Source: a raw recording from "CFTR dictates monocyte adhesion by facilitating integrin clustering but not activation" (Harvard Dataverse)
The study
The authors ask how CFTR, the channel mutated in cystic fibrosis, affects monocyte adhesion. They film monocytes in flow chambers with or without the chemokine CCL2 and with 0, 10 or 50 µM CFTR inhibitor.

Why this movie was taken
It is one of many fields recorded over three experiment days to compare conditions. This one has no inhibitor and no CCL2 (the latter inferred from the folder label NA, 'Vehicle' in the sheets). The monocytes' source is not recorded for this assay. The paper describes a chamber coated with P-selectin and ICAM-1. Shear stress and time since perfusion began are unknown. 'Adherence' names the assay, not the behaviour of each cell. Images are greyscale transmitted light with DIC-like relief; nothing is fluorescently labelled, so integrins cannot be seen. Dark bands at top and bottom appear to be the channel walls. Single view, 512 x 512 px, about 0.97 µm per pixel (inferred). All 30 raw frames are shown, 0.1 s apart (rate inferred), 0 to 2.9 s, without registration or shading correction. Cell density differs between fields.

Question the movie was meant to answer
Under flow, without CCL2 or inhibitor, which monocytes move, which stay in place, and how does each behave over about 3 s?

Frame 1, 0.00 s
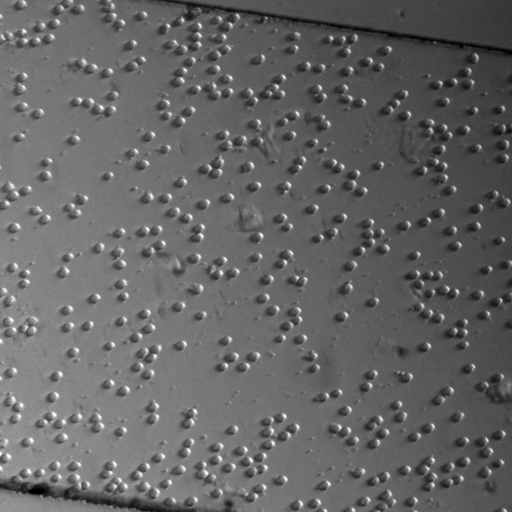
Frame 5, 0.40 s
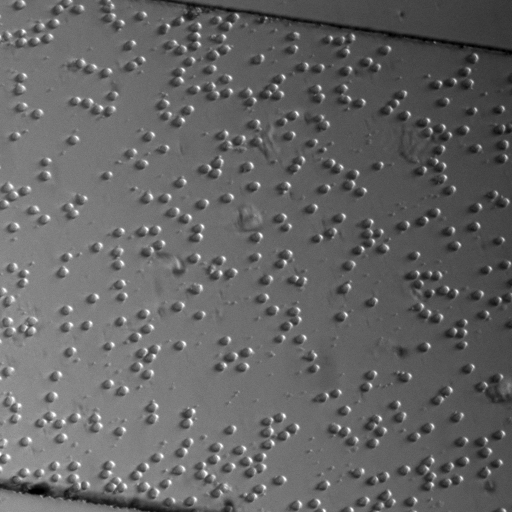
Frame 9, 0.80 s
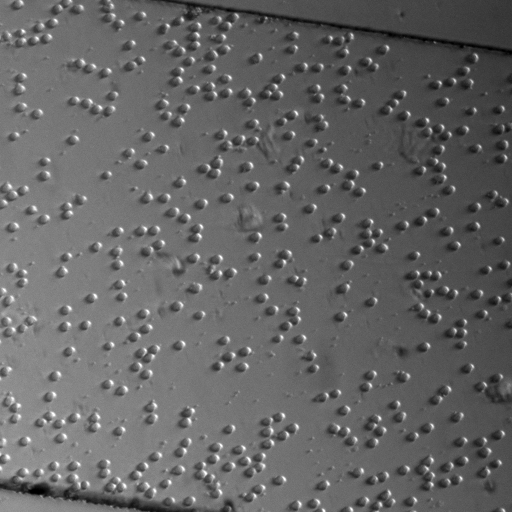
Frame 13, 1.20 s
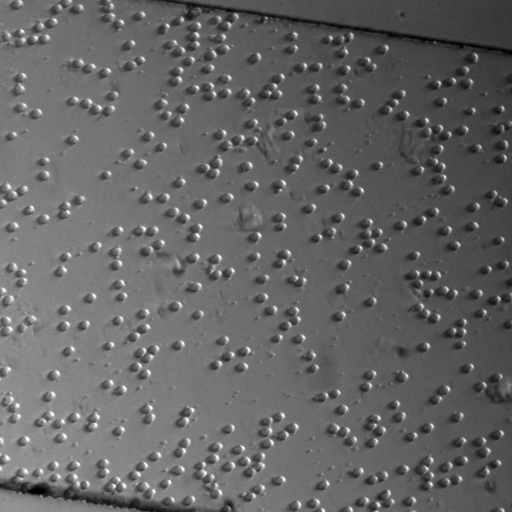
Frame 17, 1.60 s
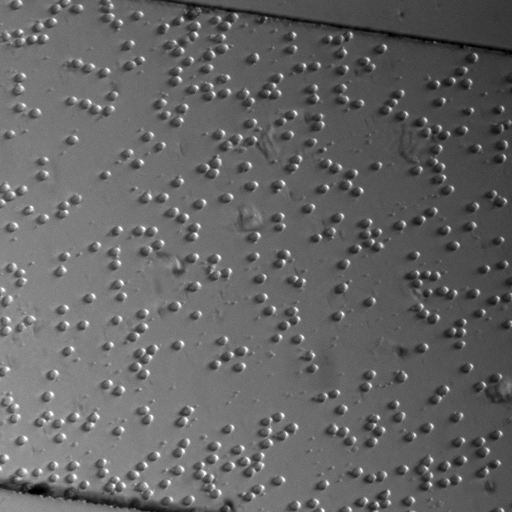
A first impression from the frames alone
Monocyte groups compact: upstream members catch up with slower leaders. In the five-cell group, the upstream members end about 7 to 9 µm downstream while the leading ones move about 4 µm, so the group tightens. One quick early step may account for part of this. In the three-cell string just above it, a rear cell also closes on the cell ahead. In the row nearer the lower wall, the leading cell hardly moves while its follower advances about 4 µm. The notes explain clusters by capture beside held cells or by settling together. A third route is a traffic jam, in which unequal rolling speeds pile cells onto slow holders. Distances are estimates by eye. Inference: leaders could be better bonded or could brake the followers by contact, while rear cells may bear more of the flow force.

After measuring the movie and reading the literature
Rolling cell groups tighten about half the time
Two named groups of rolling monocytes did get shorter along the flow as rear cells out-travelled slow cells ahead, but over three movies only 34 of 70 touching groups tightened, so catching up is at most a weak tendency and its cause is unknown.

First, what is missing. The cause cannot be tested: bonds and flow force are invisible, and the source paper could not be opened. The test for a general front-rear bias came out borderline.

Almost every monocyte here creeps downstream: 363 tracked cells moved 5.3 ± 2.6 µm in 2.9 s over still debris. The two named groups behaved as described. In the five-cell group the front two moved 3.5-3.7 µm and the three behind 5.3-7.5 µm; extent fell from 14.6 to 13.0 µm, although one gap opened. No early jump explains it. In the three-cell string the rear cell moved 11.5 µm against 3.2-4.8 µm, and extent fell from 11.2 to 6.5 µm. The row near the wall could not be identified.

Across groups, tightening is not the rule: 14 of 30 touching groups in field 8, and 34 of 70 in three no-CCL2 fields. Strict front-rear pairs closed in 22 and opened in 17 of 55 in field 8 (p = 0.36). In four fields it was 56 against 38 of 132 (p = 0.08), with field 9 reversed and fields 10 and 3 nominally positive.

Yet chance is not the whole account with any certainty. Independent speeds should make groups loosen, and they loosened less: radius of gyration +0.075 µm against +0.27 to +0.35 (p = 0 to 0.04). Reshuffling speeds only within groups leaves p = 0.02 to 0.10. With a looser link of 17 µm the radius effect is p = 0.06 to 0.18. A simulated bias of a tenth of the mean displacement each way matches the observed value. A small catch-up effect therefore fits, as does ordinary scatter; related tests were not corrected for number.

Braking has no positive evidence. Followers slow by 0.84 µm/s in 14 approaches, but pairs built from unrelated cells slow by 0.80, and real pairs too far apart to touch slow more. Weak braking is not excluded. Stable 'better bonded' leaders are doubtful: early and late speeds correlate 0.25 in field 8.

The data could mislead in three ways. A 3 s excerpt cannot show whether groups stay tight. A projected view can overlap cells at different heights, and relief shading may shift centres of touching cells by less than a micrometre, similar in size to the pooled effect though not to the 4.7 µm shortening of the string. The 20 untracked cells may include merging ones.

The nearest paper opened, PMC3281875, treats drag on touching cell pairs with one held. What is left as new is a set of spacing counts and a weak, unexplained lean.

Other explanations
1. A small real front-rear bias in touching groups (about 25-30%), cause unseen. For: the 'against' list in best_explanation. Against: field 9 reversed, link 17 weak, strict pairs p=0.08.
2. Leaders better bonded (a possible cause of 1; about 5-10%). For: front cells 4.39±0.34 vs rear 4.85±0.28 µm in field 8 and 5.49±0.37 vs 6.72±0.54 in field 10. Against: 4.72±0.49 vs 4.14±0.42 in field 9; low speed persistence. Bonds are not visible.
3. Contact braking (about 10%). For: 14 approach events, follower slows by 0.84 µm/s, p=0.003. Against: ghost pairs made from unrelated lone cells slow by 0.80, and real pairs at 15-22 µm by 1.08-1.69 µm/s, so that slowing is no evidence for braking. Post-contact closing 0.85 vs ghost 1.47±0.53 µm/s (p=0.11) leaves a weak effect open.
4. Shared local speed: a contributor, not the whole. Neighbour correlation in field 8 0.20 at 7-12 µm (p=0.03), 0.24 at 16-22 µm (p=0.001); fields 9 and 10 weak (0.23, p=0.06; 0.08, p=0.24). Within-group reshuffling keeps it and lessens, but does not remove, the excess.
5. More flow force on rear cells: under 5%; flow not measured.
6. Drift or spliced frames: under 2%. Relief-image centre bias at contact: possible at sub-µm size, untested.

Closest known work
PMC3281875 (opened, passages read), nearest: measured and simulated flow around an adherent neutrophil and a tumour cell; drag falls on touching, and moving cells are captured on the downstream side of the held one. Same: position-dependent interaction of cell pairs at a wall. Differs: heterotypic, one cell firmly held, no spacing statistics in rolling groups. PMC5663538 (opened, passages read): population rolling on selectins; no neighbour closing in those passages. PMC13685610 (opened, passages read): follow-up to the CF monocyte work; none either. Left as new: only the neighbour-spacing counts. From memory and not opened: King and Hammer's multiparticle adhesive dynamics (a check did not return it), which may already cover this.

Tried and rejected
Rejected: an early quick step; stage drift; follower slowing at contact as evidence of braking. A check matched wrong cells because the panel header shifted coordinates; redone in a check. Pairs chosen at frame 30 close more (+0.95±0.34 in field 8, +1.62±0.47 in field 9), partly because pairs are chosen for ending close; not used as evidence. Cells with a close neighbour are slower in all four no-CCL2 fields (5.02 vs 5.59 µm in field 8, p=0.04; p=0.14-0.33 in the others); not pursued. Field 3 correlations above 1 come from few pairs sharing stuck cells. Link-17 field 3: 3 of 5 groups tightened, mean radius still rose.
Untested: longer recordings, wall distance beyond lateral-block shuffling, centre-finding error in touching cells, correction for multiple tests.

